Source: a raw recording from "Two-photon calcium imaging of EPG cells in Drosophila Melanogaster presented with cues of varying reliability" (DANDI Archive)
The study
EPG neurons are head-direction (compass) cells of the Drosophila central complex. Their axons tile the protocerebral bridge, a handlebar-shaped row of glomeruli in which each half maps the full circle of directions. The authors ask how cue reliability shapes the head-direction signal and how cues are combined and learned.

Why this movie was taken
A head-fixed adult female (fly 62, 60D05/GCaMP7f) walks on a ball while a bright stripe rotates in open loop, independent of her turns; its speed, direction and position are not in the file. GCaMP7f brightens with calcium, a proxy for activity. The bridge runs across the frame. Top: fluorescence, mean of 12 planes. Bottom: same view, rise above each pixel's 20th percentile, where leftover brain movement also shows. 138 frames, 0 to 29.88 s, about 0.22 s apart, two volumes averaged per frame; motion-corrected in-plane (up to 6.1 raw px), smoothed, fixed contrast. Rotated 90 degrees, possibly mirrored; no scale. Cumulative heading (degrees): 0 at 0 s, -90 at 4 s, about -66 from 7 to 11 s, -322 at 19 to 21 s, -593 at 27 s.

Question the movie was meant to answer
How, if at all, does EPG activity along the bridge change over time while the stripe rotates and the fly turns?

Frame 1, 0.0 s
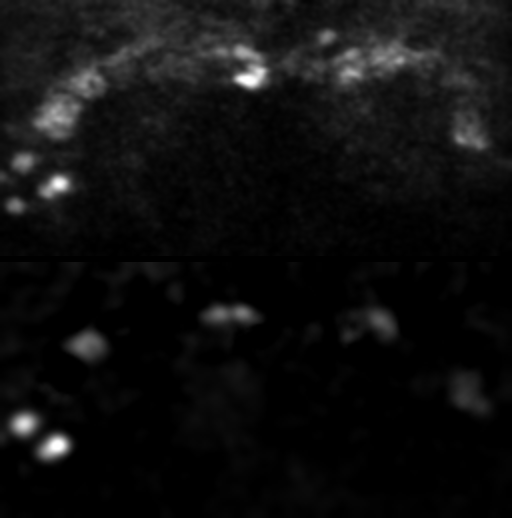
EPG neurons are the fly's compass cells. From other work, each takes input in the ring-shaped ellipsoid body and sends an axon to a bridge glomerulus. Local excitation and broad inhibition normally sustain one bump of activity on the ring, which appears as one bump in each half of the bridge. Turning signals push the bump around the map, while visual ring neurons, through plastic inhibitory synapses, tie it to landmarks. Here the stripe moves independently of the fly's turns, so self-motion and vision can disagree, and the bump could follow either, compromise or become unstable.

At the start, calcium is raised in separate groups of axons rather than along the whole bridge. In the left half as displayed, one group lies toward the outer arm and another near the midline; in the other half, one lies mid-arm and a weaker one at the outer end. Activity is therefore localised, but not a clean pair of bumps. The brightest tissue beside the midline shows little rise, so it probably reflects high indicator content or sustained calcium. The rounded bodies beyond the left outer end are probably somata, two well above baseline. One frame cannot reveal which cue is steering the compass.

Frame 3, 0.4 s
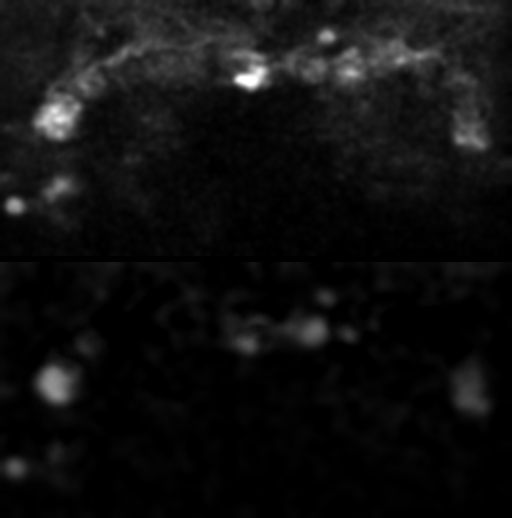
EPG activity shifts along the compass map, and both halves of the bridge shift in the same sense. In the left half, calcium rises in the outermost glomerulus while its inner neighbour first stays active, then fades. In the other half, the mid-arm group fades as glomeruli nearer the midline take over. A single bump moving around the ring should produce this matched sweep, as in earlier work where the two halves moved in parallel [PMC5440168]: excitation recruits the next EPG neurons while inhibition silences those behind. Both halves now have activity at their inner and outer ends, which are probably neighbouring headings, so the scattered groups may be one bump wrapped across the map's seam.

The fly turns fast here, about 70 degrees in the negative direction over the first second. But in another fly of this study, with the stripe under her control, negative turns carried the bump the opposite way along the bridge. Turning therefore probably did not drive this step of one to two glomeruli; the stripe is a likelier cause.

One soma vanishes outright and another dims within 0.2 s, so their earlier elevation probably reflected brain movement in depth, not activity. That movement may also distort the first glomerular step, but the shift continues afterwards.

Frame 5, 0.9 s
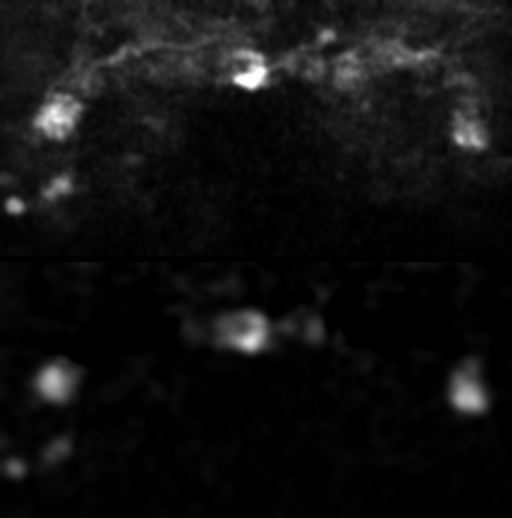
EPG activity keeps moving along the compass map in the same direction, and it now looks as if the bump is crossing the map's seam. In the right half as displayed, calcium drains steadily from the glomerulus just off the midline while the outermost glomerulus brightens. In the left half, the bump had reached the outer end, and activity now builds strongly beside the midline. Gain at the end opposite the one being left is what neighbouring ring positions should produce, so this supports the wrapped-bump reading.

The left outer glomerulus dims only slightly, so both ends of that half are active together. Probably the bump straddles the seam, with slow GCaMP7f decay prolonging the trailing edge.

The compact bright core beside the midline also brightens, but a presumed soma rises with it, so movement in depth may contribute there; the surrounding axons and the matched right outer glomerulus carry the better evidence for activity. The fly is turning quickly in the negative direction, which should push the bump the other way, so the crossing runs against her turn and visual drive is the likelier source.

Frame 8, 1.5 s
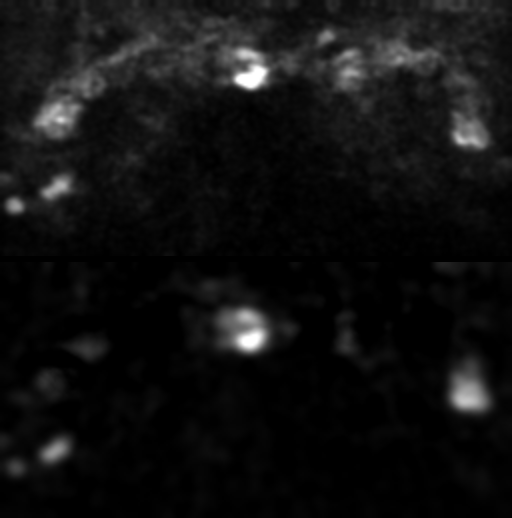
The bump finishes crossing the seam and then holds, leaving one compact group of active EPG axons in each half of the bridge. In the left half, the outermost glomerulus loses most of its excess calcium by 1.3 s, while the axons beside the midline strengthen. In the right half, the residual activity near the midline fades and the outermost glomerulus stays high. This is the cleanest pair of bumps so far, which strengthens the single-bump reading.

The trailing EPG neurons have probably been silenced by inhibition as the leading ones took over, with their signal falling as GCaMP7f releases calcium. Because the active peaks barely move, the earlier fast sweep has slowed. The fly's turning has slowed too, so slow turning alone and a balance of visual and self-motion drive would both fit.

At 1.5 s faint signal appears in the second glomerulus from the left outer end and in an inner right glomerulus. These are roughly matching headings, so this may be the start of activity elsewhere on the map rather than brain movement; a third patch, in the outermost left glomerulus, has no clear partner. One presumed soma brightens gradually, from activity or slow drift in depth.

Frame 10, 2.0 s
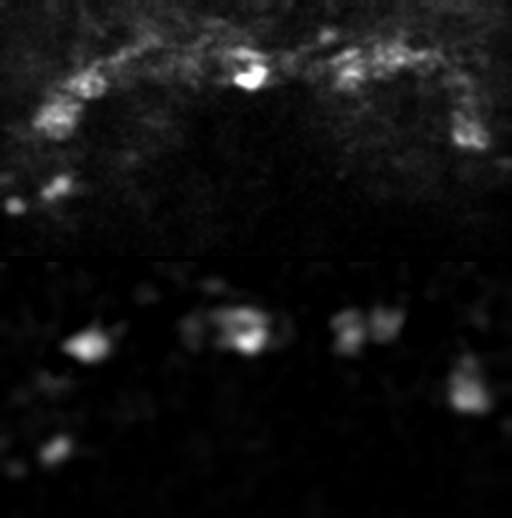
The EPG network is now building a second peak of activity away from the existing bump, rather than sliding the bump to its neighbours. In the left half, axons in the second glomerulus from the outer end, already faintly raised at 1.5 s, rise steadily to 2.0 s, while the outermost glomerulus stays low. In the right half, two adjacent glomeruli in the inner arm rise together, with little signal between them and the midline. Meanwhile, the old bump weakens modestly.

The new groups occupy roughly matching headings in the two halves, about two steps back across the seam. This favours a real network event over brain movement, and resembles a jump more than a sweep. A shift in visual drive could ignite a distant peak before inhibition silences the old one. Slow GCaMP7f decay probably exaggerates the overlap, so two lasting bumps are not established.

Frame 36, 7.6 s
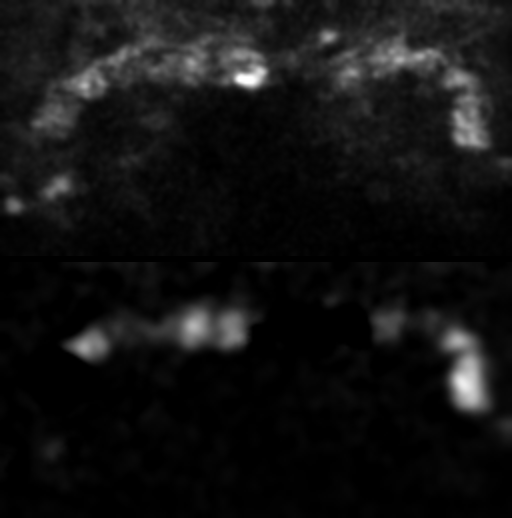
The compass network falls into a regular beat: about every 2 s activity leaves the headings past the seam, gathers at the seam itself and goes back. EPG axons in the outermost left and innermost right glomeruli peak together at about 2.4, 4.4 and 6.5 s, continuing from the peak at 0.4 s. Between these pulses the far-side group dominates, most strongly at 5.7 to 5.9 s and again at 7.4 to 7.6 s, when it includes the second glomerulus from the midline on the left and the two outermost on the right. The second-outermost left glomerulus and inner right arm, which formed the rival peak at 2.0 s, light briefly at 3.7 to 3.9, 5.0 to 5.2 and 7.6 s, when activity is changing from one group to the other.

Matched changes in both halves argue against brain movement, and the presumed somata do not pulse clearly at this beat. Turning does not follow it either: heading creeps from -78 to -90 degrees by 4 s, returns to about -68 by 5 s and then holds, while the beat keeps time. The evenly rotating stripe is probably the clock. If one beat is one lap, it moves at roughly 185 degrees per second, but its position is unknown, and an internal oscillation would also fit.

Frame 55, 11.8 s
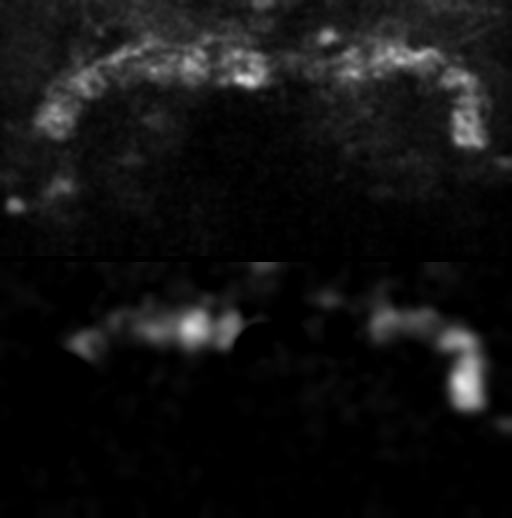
The beat goes on while the fly is still, so turning cannot be its clock. EPG axons in the outermost left and innermost right glomeruli pulse weakly at about 8.3 s, without silencing the far-side group, and strongly at 10.3 to 10.5 s, both close to the times set by the earlier pulses. Heading stays at -66 degrees from 8 to 11 s.

Before the strong pulse the far-side bump collapses: by 9.8 s calcium has weakened and spread toward mid-arm in both halves. Afterwards the seam-side peak shifts about one glomerulus (10.9 to 11.1 s) while the outermost right glomerulus reignites, and by 11.8 s the main bump dominates again and the rival is weak. The fly turns only about 7 degrees between 11 and 12 s, too little to explain this return.

The network therefore probably responds to a recurring drive, most simply the stripe's passage, and the strength of each response depends on how strongly the existing bump resists it. Weaker mid-arm activity during the strong pulse shows that the switch is not clean. Slight soma brightening at 10.3 to 10.5 s suggests that brain movement contributes, but the matched peaks suggest it is not the whole explanation.

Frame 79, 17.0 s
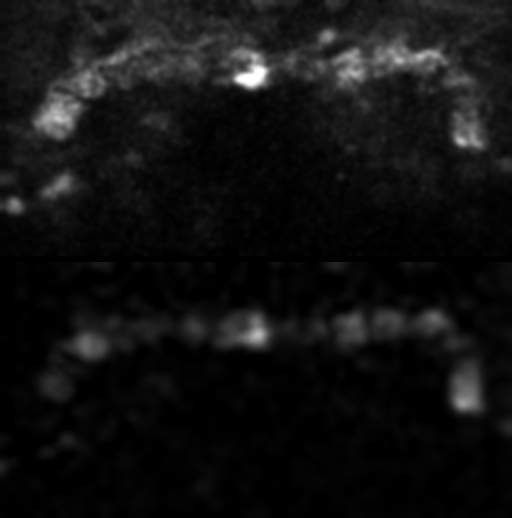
The seam pulses keep their place and timing even though the fly now turns about 200 degrees. EPG axons in the outermost left and innermost right glomeruli peak at about 12.4, 14.2 and 16.1 s, while heading runs from -73 degrees at 12 s to -274 at 17 s. A bump carried by self-motion should have shifted more than halfway round the map, so the recurring pulse is probably driven by the stripe.

Between pulses the partner group changes: at 13.1 to 13.3 s it is the second-outermost left glomerulus and inner right arm, joined by the far-side group at 13.5 s. After weak, scattered activity at 15.0 s, calcium builds at 15.3 to 15.5 s in the second-outermost left glomerulus and along the right mid-arm. By 16.1 to 16.4 s it peaks in the outermost left and inner right glomeruli, and by 16.8 s beside the midline on the left and in the outermost right one. This ordered crossing repeats the path and direction of the opening sweep. The bridge's outline barely shifts, so sideways brain movement cannot explain it.

In a fly controlling the stripe, negative turns carry the bump the opposite way, so this sweep again runs against her turning. At 17.0 s the rival peak returns in both halves, with only weak activity between, as at 2.0 s.

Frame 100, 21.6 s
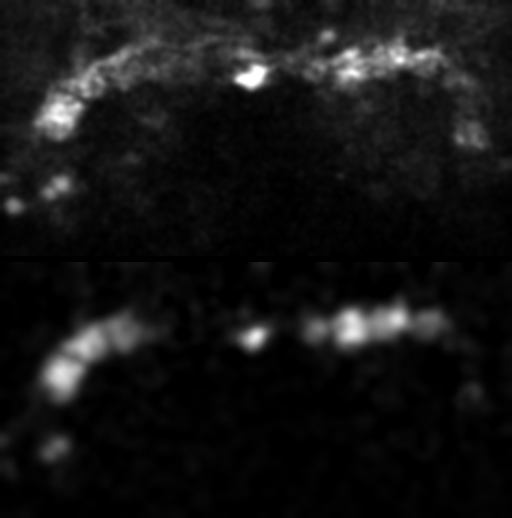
The beat continues, and one of its crossings now runs back across the seam through neighbouring headings. EPG calcium peaks in the second and third left glomeruli and the right mid-arm at 17.2 to 17.4 s, at the seam at 18.1 s, and in both the rival and far-side groups at 19.2 to 19.4 s. At 19.6 s the activity straddles the seam. By 20.1 s it is confined mainly to the outermost left and innermost right glomeruli, with axons elsewhere nearly quiet. It then moves inward on the left and toward mid-arm on the right, forming a strong matched pair by 21.2 s, opposite to the earlier sweeps.

The fly's heading is fixed at -322 degrees from 19 to 21 s, so turning did not drive this, although negative turns would push the bump that way. The rotating stripe is the likelier drive, and drift of an unstable bump remains possible. By 21.6 s the outermost left glomerulus has reignited, anticipating the next seam pulse; the fly turns only about 5 degrees from 21 to 22 s, too little to be the cause.

The compact midline core dims and rebrightens largely with the presumed somata around 20 s, so brain movement in depth probably explains much of its change.

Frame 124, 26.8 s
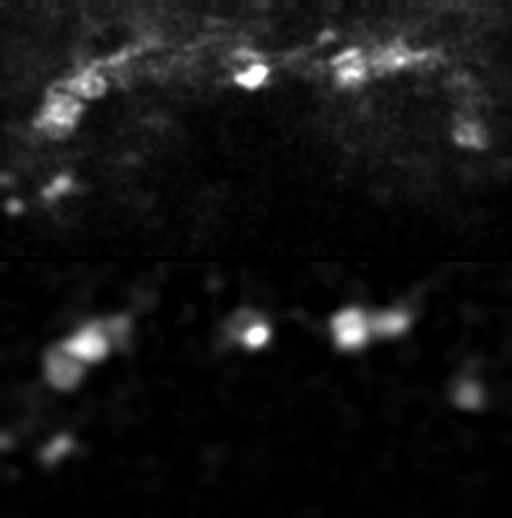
The EPG compass swings between two neighbouring heading groups on the same beat while the fly turns hard. Seam pulses in the outermost left and innermost right glomeruli come at about 22.0, 24.0 and 26.0 s. Between them calcium moves into the second and third glomeruli from the left outer end and the right mid-arm, at 22.5 to 23.3, 24.6 to 25.5 and 26.4 to 26.8 s, strongest at 25.1 to 25.3 s. The far-side group, which dominated the earlier gaps between pulses, stays silent until about 26.6 s, then reignites weakly in the outermost right glomerulus and beside the midline on the left.

The fly turns about 270 degrees in the negative direction from 22 to 27 s, yet the seam pulses return to the same glomeruli on schedule, so the recurring drive probably comes from the stripe rather than from her turns. In a fly controlling the stripe, negative turning moves the bump away from the left outer end, so it could help each move into the rival headings but should oppose each return to the seam. Why the partner group has changed is unclear: turning may have moved it, or the visual mapping may be uneven.

Somata and midline core brighten by 26.2 s, so depth movement may contribute, but they stay bright as the bump swings back.

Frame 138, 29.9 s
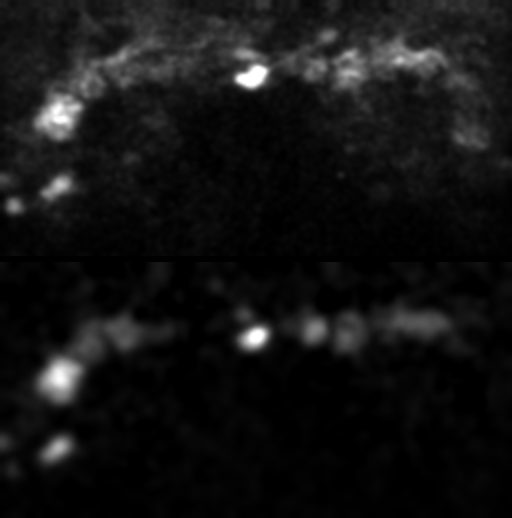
The far-side group rejoins the beat, and the last cycle looks like a circuit of the map in about 1.8 s. By 27.3 s EPG axons in the outermost right glomerulus and the left inner arm are active together with the rival group. The seam pulse follows on time: at 27.9 s the outermost left glomerulus dominates, with a weaker innermost right partner. By 28.6 s these give way to the outermost right glomerulus and axons beside the midline on the left, while the rival group stirs. The second and third glomeruli from the left outer end and the right mid-arm peak at 29.0 to 29.2 s. Activity spreads, then condenses in the outermost left and innermost right glomeruli by 29.7 s, where the next pulse was due.

This order fits the earlier sweeps, but weak left mid-arm activity leaves a jump possible from the far side to the rival group. Somata stay bright through the crossing, so it is probably neural; their dimming at 29.2 s makes depth movement a likelier contributor to the later broad pattern. Heading after 27 s is unknown, but the timing continues a beat that ignored both stillness and fast turning, which favours the stripe over her turns. An internal rhythm remains possible.

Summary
EPG neurons hold the fly's sense of direction as a bump of activity that, from other work, is sustained by local excitation and broad inhibition, pushed by turning signals and anchored by vision. Here, calcium stayed mostly in groups of axons at matching headings in the two halves of the bridge, and it followed a steady beat of about 1.95 s. On each of some sixteen beats, from 0.4 to 29.8 s, the outermost left and innermost right glomeruli, which flank the map's seam, lit together. Only the pulse at 8.3 s was weak. Between pulses activity moved elsewhere: mostly to the group just past the seam until about 12 s, to mixed headings until about 20 s, then to the rival group on the other side until about 27 s, after which the far-side group rejoined. Some transfers were ordered sweeps (0 to 1.3, 15.3 to 16.8 and, in the opposite direction, 19.6 to 21.2 s); others looked like jumps. The rotating stripe probably set the beat.

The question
EPG activity changes rhythmically, and the fly's turns do not set the rhythm. The seam pulses kept nearly the same timing and place while heading was fixed (8 to 11 s) and while she turned about 200 degrees (12 to 17 s) and 270 degrees (22 to 27 s). Some sweeps even ran against the direction in which negative turns carried the bump in a fly controlling the stripe. Another trial of this fly lacks the beat, and two other flies watching a rotating stripe show one about twice as long (3.85 s), as preset stripe speeds would produce. If one beat is one lap, the stripe moves at about 185 degrees per second. The bump does not clearly circle the whole map on every beat, so it follows the stripe imperfectly. The stripe's position was not recorded, so visual driving is inferred, and turning may still influence the changing partner group. Depth movement clouds some amplitudes but does not explain the beat.

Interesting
1. Two heading groups sometimes coexist, for example at 2.0, 7.6 and 27.3 s. A fast stripe may ignite a new peak before inhibition removes the old one, or the network may hold competing visual and self-motion estimates. I am moderately sure the peaks are real, but slow GCaMP7f decay could exaggerate overlap. Faster imaging with the stripe logged, several stripe speeds and a dark trial would test this.

2. The halves match in timing but not in strength: at 29.9 s the outermost left glomerulus far outshines its right partner. The outermost left axons are also brighter at baseline, and the difference largely disappears when each rise is taken relative to baseline, so unequal indicator content or focal plane is the likelier cause. My confidence in a neural asymmetry is low. A second, calcium-insensitive label would help.

3. The midline core brightens more persistently after about 16 s, and at 21.6 and 29.9 s it stays bright while the adjacent left glomerulus is quiet. It does not follow the beat well and changes mainly with a presumed soma, so I favour tissue moving in depth over a different cell type. Plane-by-plane analysis and sparse labelling would decide.

